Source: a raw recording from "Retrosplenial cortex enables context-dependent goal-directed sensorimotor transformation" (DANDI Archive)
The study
Thirsty head-fixed mice learn to lick for water within 1 s of a 3 ms whisker deflection, but only during one of two background noises, alternating every 20 trials. Licking after a 10 ms tone is always rewarded. The authors ask how context changes the flow of cortical activity from sensation to movement.

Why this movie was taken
One of many sessions, not chosen for its content. Awake mouse RD045, left dorsal cortex through cleared skull, widefield; single cells are not resolved. GCaMP6f in layer 2/3 excitatory neurons (line inferred): brighter means more population calcium, but blood volume also alters brightness (no haemodynamic correction). One dF/F panel, minus each pixel's 25th percentile, -1.8% (black) to +3.7% (white). 200 frames, 0-29.85 s, 15 raw frames averaged each (0.15 s), lightly smoothed; pixels 27.8 µm. Anterior right, lateral up, midline at bottom; top right corner is outside the brain and can flicker. Brown noise (whisker unrewarded). Events: 2.9 s whisker, no lick; 13.0 s tone, lick ~13.4 s, water; 23.1 s whisker, lick ~23.6 s, no water. Other movements unlisted. Approximate positions (x,y %): whisker S1 (36,42), S2 (34,26), auditory (26,18), tongue/jaw S1 (61,41), tongue/jaw M1 (74,52), anterolateral motor (80,66), whisker M1/M2 (70,81), retrosplenial (43,90).

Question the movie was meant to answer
Does cortical brightness change around each stimulus or lick, where and when, and do the trials differ?

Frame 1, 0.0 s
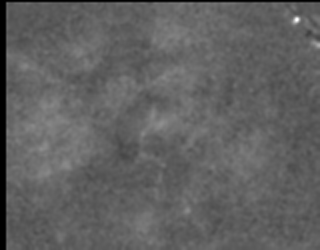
This is the left dorsal cortex of a thirsty, awake mouse, where layer 2/3 excitatory neurons carry GCaMP6f, so each pixel pools calcium from many cells and their processes. A whisker deflection normally travels through brainstem and thalamus to whisker S1, which excites S2 and whisker motor cortex; a tone reaches auditory cortex at the lateral posterior edge. Tongue and jaw motor areas and anterolateral motor cortex help plan and drive licking, while tongue-jaw S1 receives the resulting touch and movement feedback. Brown noise tells the mouse that whisker touch earns nothing, whereas the tone still pays. The coming trials (a withheld lick, a rewarded tone lick and an unrewarded whisker lick) let us compare sensory responses with activity tied to movement.

At present, 2.9 s before the first stimulus, the cortex is quiet and close to its low reference level. Whisker S1, S2 and the licking motor areas show no distinct focus. The posterior cortex, probably including visual areas, is only slightly brighter, as is a small patch medial and anterior to whisker S1, perhaps ongoing spontaneous activity. Thin branching lines nearby look like vessels, so blood volume or slight brain motion may contribute to the contrast there.

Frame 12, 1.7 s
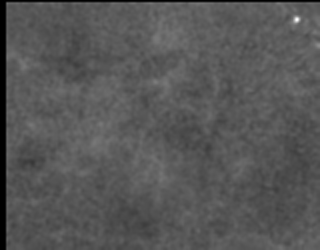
The resting cortex is producing brief, local bouts of spontaneous activity, then settling before any task stimulus arrives. By 0.3 s, populations in and around whisker S1 brighten, including the patch noted earlier medial and anterior to it, together with the auditory area and posterior, probably visual, cortex. The whisker-area signal largely fades by 0.6 s, while auditory and posterior activity lingers. At 0.8 s a weak patch appears between tongue-jaw S1 and M1. Retrosplenial cortex then brightens on its own at about 0.9 s and is nearly back down by 1.1 s.

Rises and falls within a few tenths of a second fit bursts of layer 2/3 firing reported by GCaMP6f better than slower blood-volume changes, though the latter may add to the broad dimming. Unlisted whisking or posture shifts could drive some of this, and the continuous noise may contribute in auditory cortex. By 1.7 s these foci have mostly gone and licking motor areas show no clear focus. Whisker S1 is quiet for the moment, but its spontaneous brightening warns against calling every later patch evoked.

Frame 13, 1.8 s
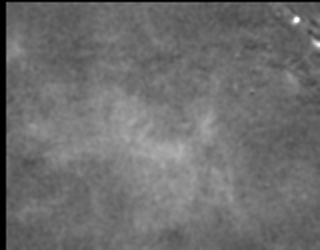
A new burst of spontaneous activity sweeps central sensorimotor cortex, more than a second before the first whisker stimulus. Within a single 0.15 s step, populations along the anteromedial side of whisker S1 brighten. The brightening continues into a stronger patch farther medial and anterior, probably limb S1, and a separate focus just medial to tongue-jaw S1. A weaker, diffuse rise reaches medial motor cortex toward whisker M1/M2, and a faint band extends into posterior cortex. Anterolateral motor cortex shows no comparable focus.

The jump is too fast for slow blood filling, but it also lifts nearly all visible cortex at once (by about 0.6% at the median), and paired light-dark lines at the anterior lateral edge hint at slight brain motion. In a GFP control mouse, whose signal cannot report calcium, medial cortex brightens by 1% or more in one step as the brain shifts. The diffuse medial rise is therefore not secure as firing, whereas the local patches fit layer 2/3 calcium better. Joint engagement of probable limb S1 and motor cortex suggests an unlisted limb, posture or whisking movement, combining motor commands with touch and body-position feedback.

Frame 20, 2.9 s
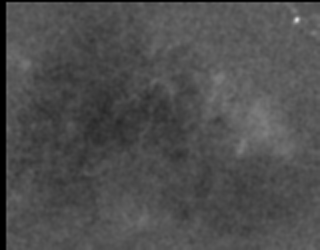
The spontaneous burst leaves central sensorimotor cortex and activity moves posteriorly, so whisker S1 meets the first whisker stimulus at low population calcium. Around 2.0 s the activity extends back from the whisker and limb areas. By 2.1 s it is strongest in posterior, probably visual, cortex, and a small hotspot there peaks near 2.5 s before the region falls quiet by 2.9 s. This relay between areas suggests a travelling spontaneous pattern or a change in arousal or movement. The dimming of whisker S1 and, around 2.5 s, medial motor cortex probably reflects less firing and calcium clearance, with a possible blood-volume contribution.

A separate, diffuse rise now occupies frontolateral cortex around tongue-jaw M1 and toward anterolateral motor cortex. It was already faintly building by 2.7 s, so the whisker deflection cannot have started it; ongoing orofacial activity is one guess. Retrosplenial cortex is slightly brighter too. Whisker S1 and S2 show no evoked focus yet, though this frame may include too little time after the deflection for GCaMP6f to report one.

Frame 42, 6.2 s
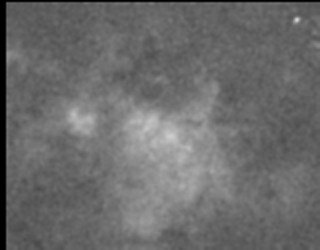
Whisker S1 probably answers the unrewarded touch, but weakly and briefly. Its medial part brightens by about 1% between 2.9 and 3.2 s as a small patch, then eases by 3.3 s. Few changes there over the same span are as large, and touches in another session of this mouse light the same place at the same delay. S2 forms no focus, and much of cortex recovers at the same time, so a rebound from the preceding dim phase remains possible. By 3.5 s activity lies between whisker S1 and tongue-jaw S1, probably in face-related S1. By 3.9 s it extends diffusely toward tongue-jaw M1 and anterolateral motor cortex, yet no lick follows.

Spontaneous activity then returns. Posterior, probably visual, cortex flips from dark to bright between 4.0 and 4.2 s, too fast for blood clearance. Auditory and posterolateral cortex follow at 4.5 s with a compact hotspot, and probable limb S1 builds from 4.6 s. By 5.6 s strong patches occupy limb S1 and cortex just behind tongue-jaw S1; at 5.8 s the lateral patch peaks as activity reaches anterolateral motor cortex. It has largely collapsed by 6.2 s, while limb activity grows toward retrosplenial cortex, with a separate posterior, probably visual, focus. Unlisted face and limb movement could drive this sequence.

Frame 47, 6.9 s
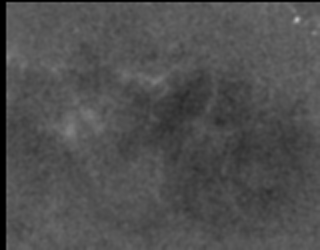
The spontaneous bout collapses, and sensorimotor cortex falls into a quiet phase. Probable limb S1 and its medial extension lose most of their signal between 6.2 and 6.5 s, a speed that fits population firing stopping and calcium being cleared. As they fade, a small focus appears at the anterior lateral edge of cortex at 6.3 s and is nearly gone by 6.6 s; it may be brief orofacial activity, though motion at this edge could contribute.

Cortex just behind tongue-jaw S1, the site of the strong patch at 5.6 s, then becomes darkest around 6.8 s, and motor cortex also dims. Reduced firing could explain this, but so could activity-driven blood inflow, since the added haemoglobin absorbs light about a second after the activity.

Probably visual cortex, quiet at 6.6-6.8 s, reactivates weakly near its earlier focus at 6.9 s, again without a listed stimulus.

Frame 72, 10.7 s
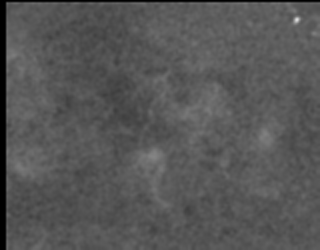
Spontaneous activity returns in a new order: retrosplenial cortex first, then auditory, mouth-related and probable visual cortex, all without a listed stimulus. Retrosplenial cortex brightens alone at 7.2 s. Auditory cortex and the adjoining S2 brighten by 7.5 s, while posterior cortex dims and stays low through 8.1 s. A focus appears in tongue-jaw S1 at 7.8 s, with weaker activity toward tongue-jaw M1 and in probable limb S1.

By 8.7 s the mouth-area activity reaches back toward whisker S1, and auditory cortex remains active. The bout peaks at 9.0 s in two compact foci, one in tongue-jaw S1 and one in tongue-jaw M1. Unlisted jaw or tongue movement could pair them in this way, through motor commands and sensory feedback. Posterior cortex recovers into a broad arc at 9.4 s, is strongest near 9.8 s, and contracts to a posterior patch by 10.1 s. At 10.7 s only small foci remain, mainly in probable limb S1 and just anterior to tongue-jaw M1; the curved line beside the limb focus is probably a vessel.

Auditory cortex can therefore brighten without the tone, so a tone response must be judged by its timing.

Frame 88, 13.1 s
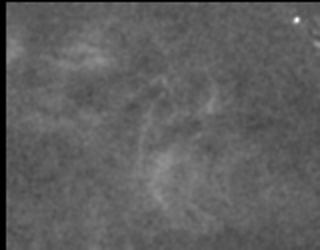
Auditory cortex is now probably responding to the tone, about 0.1 s after it began and before the lick. A compact focus at its border with S2 is absent through 12.9 s and clear at 13.1 s, on top of a slight rise over the previous half second. The timing suits the fast auditory pathway through thalamus, although this area has brightened spontaneously before. Activity in limb S1 and posterior cortex also rises modestly, so the response comes on top of ongoing activity. Anterolateral motor cortex and tongue-jaw M1 have no clear focus yet; the narrow streak near tongue-jaw S1 is probably vascular.

Before this, limb S1 produced another burst. Its focus strengthened at 11.1 s, with brief activity along the whisker S1-S2 border and in tongue-jaw S1, then peaked at 11.4 s and extended medially while frontolateral cortex dimmed. Unlisted movement is a likely cause. By 12.3 s most of the cortex had dimmed, through reduced firing and perhaps blood inflow, leaving auditory cortex quiet before the tone.

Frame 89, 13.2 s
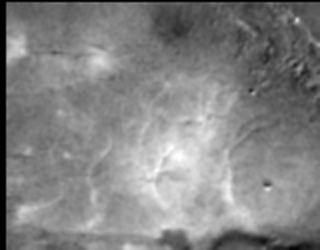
The mouse has probably begun moving, about 0.2 s after tone onset and 0.2 s before the listed lick. Within one 0.15 s step the signal rises across much of dorsal cortex, most strongly in probable limb S1, where it gains about 2%, with spread toward tongue-jaw S1 and medial motor cortex. Limb or posture adjustment and early jaw or tongue movement could combine motor commands with body feedback here; a tone-triggered arousal surge is another possibility.

The auditory-S2 border focus intensifies at the same site as at 13.1 s, strengthening the case for a tone response. Anterolateral motor cortex rises only diffusely, without a distinct focus, so this frame does not isolate a lick-planning signal.

Vessels now stand out as paired light and dark edges, and the anterior lateral and midline borders are distorted, so the brain has shifted. That supports movement but limits what can be called calcium. In a GFP control mouse, movement alone brightens medial frontal and retrosplenial cortex about as much, and the limb site by only a little over 1%. The limb excess is therefore probably layer 2/3 firing, whereas the medial rise is not secure.

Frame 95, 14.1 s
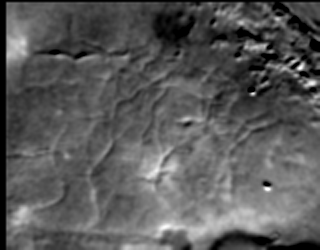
The tone-lick sequence now recruits most of dorsal cortex, most strongly probable limb S1. Its signal surges at 13.3 s, around lick onset, and extends anterolaterally to the medial border of tongue-jaw S1. Because the rise began at 13.2 s, tongue contact or water cannot have started it. Posture and forelimb movements as the mouse reaches for the spout probably send body feedback alongside motor commands, with reward-related arousal possibly adding to the breadth.

The auditory-S2 response spreads into a band, while a separate posterior, probably visual, focus appears. Both fade by 13.8 s, as expected if the brief tone gives a transient response. The patch beside tongue-jaw S1 outlasts them, then collapses by 14.1 s, leaving a small limb focus and a raised medial frontal band near whisker M1/M2. Anterolateral motor cortex rises only diffusely.

Vessel edges sharpen through 14.1 s, consistent with continued movement. A GFP control mouse keeps a similar bright band along the midline while its brain is shifted, so the band need not be motor cortex firing. Activity-driven blood inflow may deepen the late dimming. No comparable surge followed the withheld-lick whisker trial.

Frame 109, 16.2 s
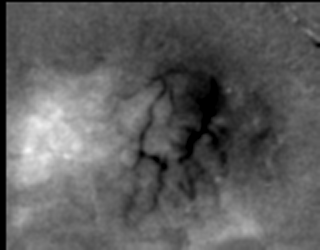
Blood supply is now catching up with the tone-lick activity: pial arteries over tongue-jaw and limb S1 are probably dilating, and the extra haemoglobin absorbs light. Dark signal appears by 14.4 s in a trunk near tongue-jaw S1, about 1 s after the surge, and extends into medial branches toward limb S1 by 14.8 s. A second tree beside whisker S1 is distinct by 15.2 s, and both deepen through 16.2 s. Their medial tapering suggests middle cerebral artery branches. A GFP control mouse shows a similar darkening about 1 s after it moves, so this reports blood rather than silent neurons around tongue-jaw S1.

Limb S1 briefly reactivates at 14.4 s and fades by 14.8 s. The displaced vessel edges largely disappear by 15.3 s, then return with reversed contrast at 15.9-16.1 s, so the mouse probably moves again.

A separate rise builds in posterolateral cortex from 15.5 s, then jumps in probable visual cortex at 16.2 s without a listed stimulus, just after this new movement. The slow build could be optical, but the jump is too large and local. Medial frontal cortex stays bright mainly while the brain is displaced, so little of that is secure as firing.

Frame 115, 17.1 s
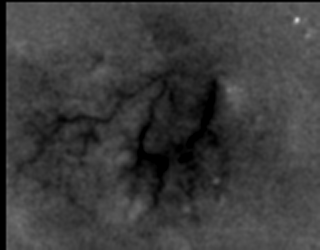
Probable visual cortex completes its spontaneous burst, and local blood supply then appears to follow. The activity shifts anteriorly toward the back of whisker S1, peaking at 16.6 s in two foci, perhaps in higher visual or parietal areas. Both persist at 16.8 s, then collapse by 17.1 s as firing drops and calcium clears. No listed stimulus explains the burst; arousal or movement might.

As the foci fade, a dark branching vessel emerges between them, running posteriorly from near whisker S1, about 0.9 s after the 16.2 s jump. That lag resembles the one after the lick, so arterial dilation is likely, although fading calcium signal also unmasks a vessel faintly visible earlier.

The darkness around the tongue-jaw S1 trunk narrows by 16.6 s, suggesting partial recovery there, whereas the tree beside whisker S1 thickens again by 17.1 s. The medial frontal brightness largely fades by 16.5 s as the shifted brain edges settle, so much of it was probably optical. A small patch medial to whisker S1, brightest at 16.6 s, lingers weakly.

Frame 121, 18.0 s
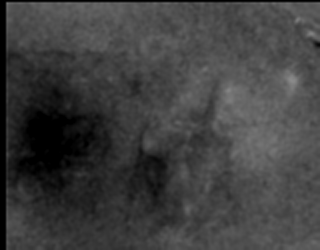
Blood delivery to probable visual cortex now spreads from arteries into the surrounding tissue, while mouth-related motor cortex starts a new spontaneous bout. The posterior vessel thickens at 17.2-17.4 s, then loses its outline as darkness fills the territory around it by 17.7 s. This order supports the arterial-dilation reading: surface arteries probably widened first, then blood filled the smaller vessels, following the burst that began at 16.2 s. Falling calcium may add to the dimming. Around limb S1 the darkness is broadest near 17.4 s and then shrinks, while the tongue-jaw trunk thins, so blood volume there is recovering.

At 17.9 s, within one step, tongue-jaw S1 and a distinct focus in anterolateral motor cortex brighten together, too fast for blood clearance alone. By 18.0 s the activity spreads through tongue-jaw M1, and a small anterior lateral spot appears. With no stimulus listed, self-initiated jaw or tongue movement is a likely cause; the newly distorted anterior lateral border hints at movement but makes that spot uncertain.

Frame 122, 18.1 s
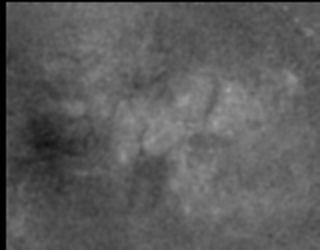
The spontaneous bout that began in mouth-related cortex is overtaken by a step that lifts nearly the whole visible cortex within 0.15 s, by about 0.8% at the median. Whisker S1 and probable limb S1 gain most, brightening on both sides of the dark vessel between them, with a compact focus at the posteromedial edge of whisker S1. Tongue-jaw S1, medial motor cortex and auditory-posterolateral cortex rise too, and tongue-jaw M1 more modestly, whereas anterolateral motor cortex changes little. A mouth movement growing into whisker, limb or posture movement could explain this order, as could an arousal surge; no stimulus is listed.

Probable visual cortex also lightens, too quickly for blood clearance alone. Renewed firing over blood-darkened tissue is one explanation, but a step shared by so much of the cortex, just as the anterior lateral border shifts and settles, may be partly optical. Its core and the patch medial to limb S1 stay dark, so residual blood may be hiding activity there. The small anterior lateral spot persists as the distorted border partly settles, which slightly strengthens a neural origin.

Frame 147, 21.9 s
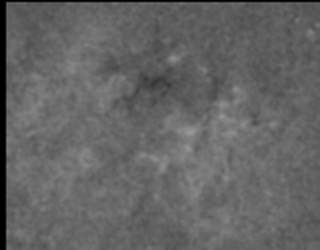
The sensorimotor bout ends, and spontaneous activity returns in posterior cortex before spreading forward. By 18.8 s whisker and limb S1 have dimmed, while probable visual cortex stays dark and the darkness reaches toward retrosplenial cortex. Lingering blood volume and reduced firing probably combine here, and the lightening at 18.1 s was only transient.

Auditory cortex and mouth-related cortex between tongue-jaw S1 and M1 form separate foci from 19.2 s. Probable visual cortex, darkened again at 19.2 s, loses most of that darkness within one 0.15 s step and is strongly bright by 20.1 s. Blood cannot clear that fast, so a pause in firing ended there, and the compact focus shows renewed activity. By 20.7 s activity spans posterior cortex, whisker S1 and limb S1, then contracts posteriorly by 21.3 s. With no listed stimulus, arousal or movement could drive this.

The vessel tree beside whisker S1 darkens again from 21.5 s, about 0.8 s after the broad activation, and is still dark at 21.9 s as posterior activity fades. This fits delayed blood inflow and shows that a spontaneous bout without a listed lick can recruit it.

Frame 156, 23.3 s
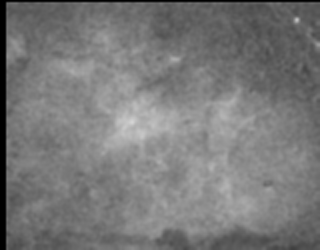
Whisker S1 is active around the second whisker touch, but its rise starts before it. Medial whisker S1 brightens by about 1% at 22.9-23.0 s, just ahead of the 23.1 s touch, with a compact spot, and eases slightly at 23.1 s. It then gains another 0.6% by 23.3 s, about 0.2 s after the touch and 0.3 s before the listed lick, becoming the strongest patch and extending toward limb S1. That second gain suits a touch response, but it is smaller than the spontaneous rise it follows, and S2 hardly changes. Whisker M1/M2 and most of dorsal cortex brighten too, anterolateral motor cortex only diffusely. The midline border distorts as before the tone lick, so the mouse has probably begun moving; this makes part of the broad rise unreliable.

Beforehand, auditory cortex bursts without a tone, building from 22.2 s, peaking at 22.5 s across a dark vessel, then fading. Tongue-jaw M1 is already elevated from 22 s, well before the touch, so its activity cannot be purely evoked and may reflect orofacial activity. Darkness beside whisker S1 has mostly cleared, so blood is unlikely to hide a strong touch response.

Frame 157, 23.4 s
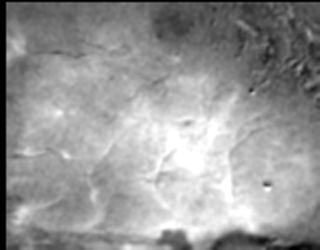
The mouse is probably committing to movement: within one 0.15 s step, about 0.2 s before the listed lick, activity surges through sensorimotor cortex. The strongest signal moves from medial whisker S1 into probable limb S1 and adjoining motor cortex, where it reaches the display limit. Whisker M1/M2 and medial frontal cortex brighten strongly too, whereas anterolateral motor cortex rises only diffusely and whisker S1 forms no sharper focus of its own. Posture and forelimb adjustment, combining motor commands with body feedback, is the likeliest source of the limb patch, perhaps with arousal.

The tone trial had a similar surge at the same lead before its lick, and the withheld-lick trial did not show one. The shared pattern therefore probably reflects preparing and making the movement rather than touch, sound or water. Paired light-dark vessel edges now run across the cortex, so the brain has shifted. In a GFP control mouse, such a shift brightens medial frontal and retrosplenial cortex by a similar amount, so their rise is not secure as firing. It brightens the limb site by only a little over 1%, less than the 2% or more gained here in one step, so most of that patch is probably calcium.

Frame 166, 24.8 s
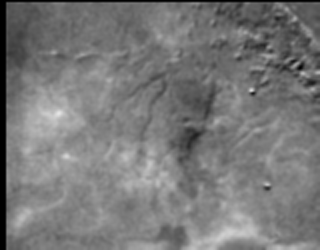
The unrewarded lick is followed by the limb-area surge drawing inward, then moving back across the body map. At 23.7 s, just after lick onset, whisker M1/M2 and medial frontal cortex are already dimming while probable limb S1 stays bright. A compact focus appears posteromedial to it by 23.9 s and dominates at 24.3 s, as the anterolateral part fades. This may be a shift from forelimb to hindlimb or trunk S1 as the mouse adjusts its posture. Tongue-jaw S1 rises only diffusely.

Darkness emerges medial to tongue-jaw S1 at 24.6 s and deepens along the arterial trunk by 24.8 s, about 1.2 s after the surge. The tone lick had a similar site and lag, so this surge and its probable blood inflow do not require water.

Vessel edges nearly vanish around 24.0 s, then return with reversed contrast, so the brain has shifted the other way and movement probably continues. Meanwhile, probable visual cortex brightens from 24.3 s without a listed stimulus.

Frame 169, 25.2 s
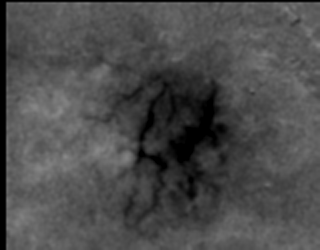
The blood supply to sensorimotor cortex is now surging after the unrewarded lick, probably delivering extra oxygen and glucose to tissue whose neurons fired hard from about 1.8 s until 0.8 s ago. The arterial trunk beside tongue-jaw S1 darkens first. By 25.1 s the tree beside whisker S1 and its medial branches toward limb S1 also stand out. By 25.2 s both trees thicken and the darkness around the trunk merges across neighbouring tissue, some of it at the display floor. This vessel-then-tissue order fits surface arteries dilating before smaller vessels fill. The similar two-tree pattern after the tone lick further supports an inflow tied to activity and movement rather than water.

Neural signal recedes meanwhile: the probable visual focus largely fades by 25.1 s, and the medial frontal band and mottled limb activity dim. Only a small patch survives behind the posterior tree, so limb activity may be partly masked by blood. The shifted vessel edges have nearly gone, suggesting vigorous movement is ending.

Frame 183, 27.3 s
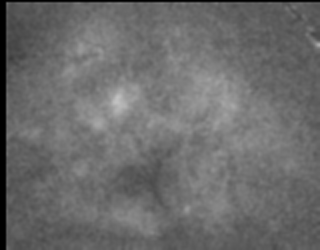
The blood-flow response to the unrewarded lick peaks and then recedes, while spontaneous activity returns in mouth and whisker cortex. Darkness is greatest at 25.5-25.7 s, about 2 s after the surge began and 1 s after limb activity last peaked, when the two arterial trees merge into one patch across limb S1. It then clears from lateral to medial: the tongue-jaw trunk thins by 25.9 s, fine branches reappear by 26.6 s, and only a faint medial patch remains at 27.3 s. Dilated arteries are probably regaining tone as the extra blood drains. The late medial darkness may reflect activity having shifted posteromedially at 24.3 s, delaying inflow there.

With no listed stimulus, activity appears beside tongue-jaw S1 from 26.1 s and reaches diffusely toward tongue-jaw M1 by 27.0 s; orofacial movement is one guess. At 27.2 s it peaks just as a compact focus appears in whisker S1. At 27.3 s the whisker focus remains while the mouth patch spreads and weakens, with weaker patches near auditory and in retrosplenial cortex. Self-initiated whisking together with mouth movement could drive this, and even a sharp whisker S1 focus therefore need not mean an imposed touch.

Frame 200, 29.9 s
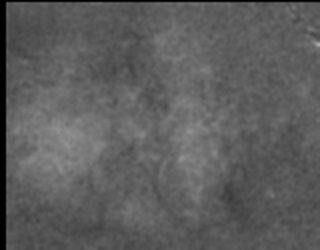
The cortex ends the recording in spontaneous activity, well after the last listed event. The whisker S1 focus collapses by 27.8 s. By 28.2 s cortex at and behind it darkens, from reduced firing, blood inflow or both. The curved vessel near limb S1 also sharpens again at 28.2 s, so blood there recovers unevenly.

Auditory cortex forms a small focus at 28.5 s. By 28.9 s probable visual cortex turns from dark to broadly active, together with a medial motor band reaching toward whisker M1/M2, perhaps through arousal or unlisted movement. The motor band weakens first, while posterior activity peaks at about 29.3 s and has only partly faded by 29.9 s. A dark patch now near whisker M1/M2, about 1 s later, fits delayed inflow.

Across the trials, the two lick trials share a pre-lick limb surge and later vascular darkening, which the withheld-lick trial lacks, although similar vessel darkening also followed spontaneous posterior bursts. A weak whisker S1 rise followed the first touch; the second touch fell on a rise already under way, so touch-specific responses remain uncertain.

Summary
Sensory input reaches cortex through thalamus and spreads to motor areas; movement then returns body feedback, and firing recruits blood flow. The movie shows layer 2/3 population calcium, mixed with blood volume and brain shift, against strong spontaneous activity: bouts pass through limb, mouth, auditory and probable visual cortex without listed stimuli (for example 1.8-2.5, 5.6, 9.0, 11.4, 16.2 and 20.1 s). The 2.9 s whisker touch, with no lick, is followed by a weak, brief rise in medial whisker S1 (about 1%, to 3.2 s), then modest face and frontolateral activity. After the 13.0 s tone, an auditory-S2 focus appears at 13.1 s, and a broad surge, strongest in probable limb S1, begins at 13.2 s, before the lick. Medial whisker S1 rises at about 22.95 s, just before the 23.1 s touch, gains more by 23.3 s, and a similar limb surge follows at 23.4 s, again before the lick. About 1 s after each surge, probable arteries darken near tongue-jaw and whisker S1, suggesting dilation. This lasts seconds, then recedes as spontaneous activity continues.

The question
Partly. Cortical signal clearly changes around both licks. The surges at 13.2-13.3 and 23.4 s centre on probable limb S1, starting about 0.2 s before each lick; vascular darkening follows (14.4-16.2, 24.6-25.7 s). The withheld-lick trial lacks both. The limb site gains about 2.5%, against 1.1-1.3% when a GFP control mouse moves, so much of it is probably calcium; the accompanying medial frontal and retrosplenial brightening is matched by that control and is not secure. Control mice elsewhere also show positive midline and frontal signals (PMC8285666). The tone probably activates the auditory-S2 border (13.1-13.2 s). The first touch probably gives a weak whisker S1 response at 3.0-3.2 s without an S2 focus; the second cannot be separated from a rise that preceded it and from movement. Anterolateral motor cortex rises only diffusely around the licks. With one trial per type, brain shift and one context, neither context effects nor reward effects can be separated.

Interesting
1. The pre-lick surge favours probable limb cortex over anterolateral motor cortex. The mouse may brace or reach before its tongue moves. In another session of the same mouse, a whisker trial without a lick also lit this limb site as the brain shifted, which favours body movement over lick planning. The pattern is clear in two trials here; its cause is moderately likely. Test: film paws and jaw, and align activity to each movement's onset in GCaMP and GFP mice.

2. Vessel trees darken after both licks, rewarded or not, but also after the spontaneous posterior bursts (17.1 and 21.5 s), each time near the tissue that had been active. Local demand therefore explains much of it. A GFP mouse shows a similar darkening about 1 s after movement, so it reports blood; whether movement-linked arousal adds dilation is open. Confidence is high for blood, moderate for local coupling. Test: measure haemoglobin and artery diameter with pupil size, matching bursts for calcium amplitude.

3. Whisker S1 forms a compact focus at 27.2 s without a listed touch, as mouth cortex peaks. Self-generated whisking or internal activity could drive it, and might alter how a touch is processed, as the rise just before the 23.1 s touch may have done. The focus is clear, its cause unknown. Test: track whiskers and sort touch trials by preceding S1 activity.

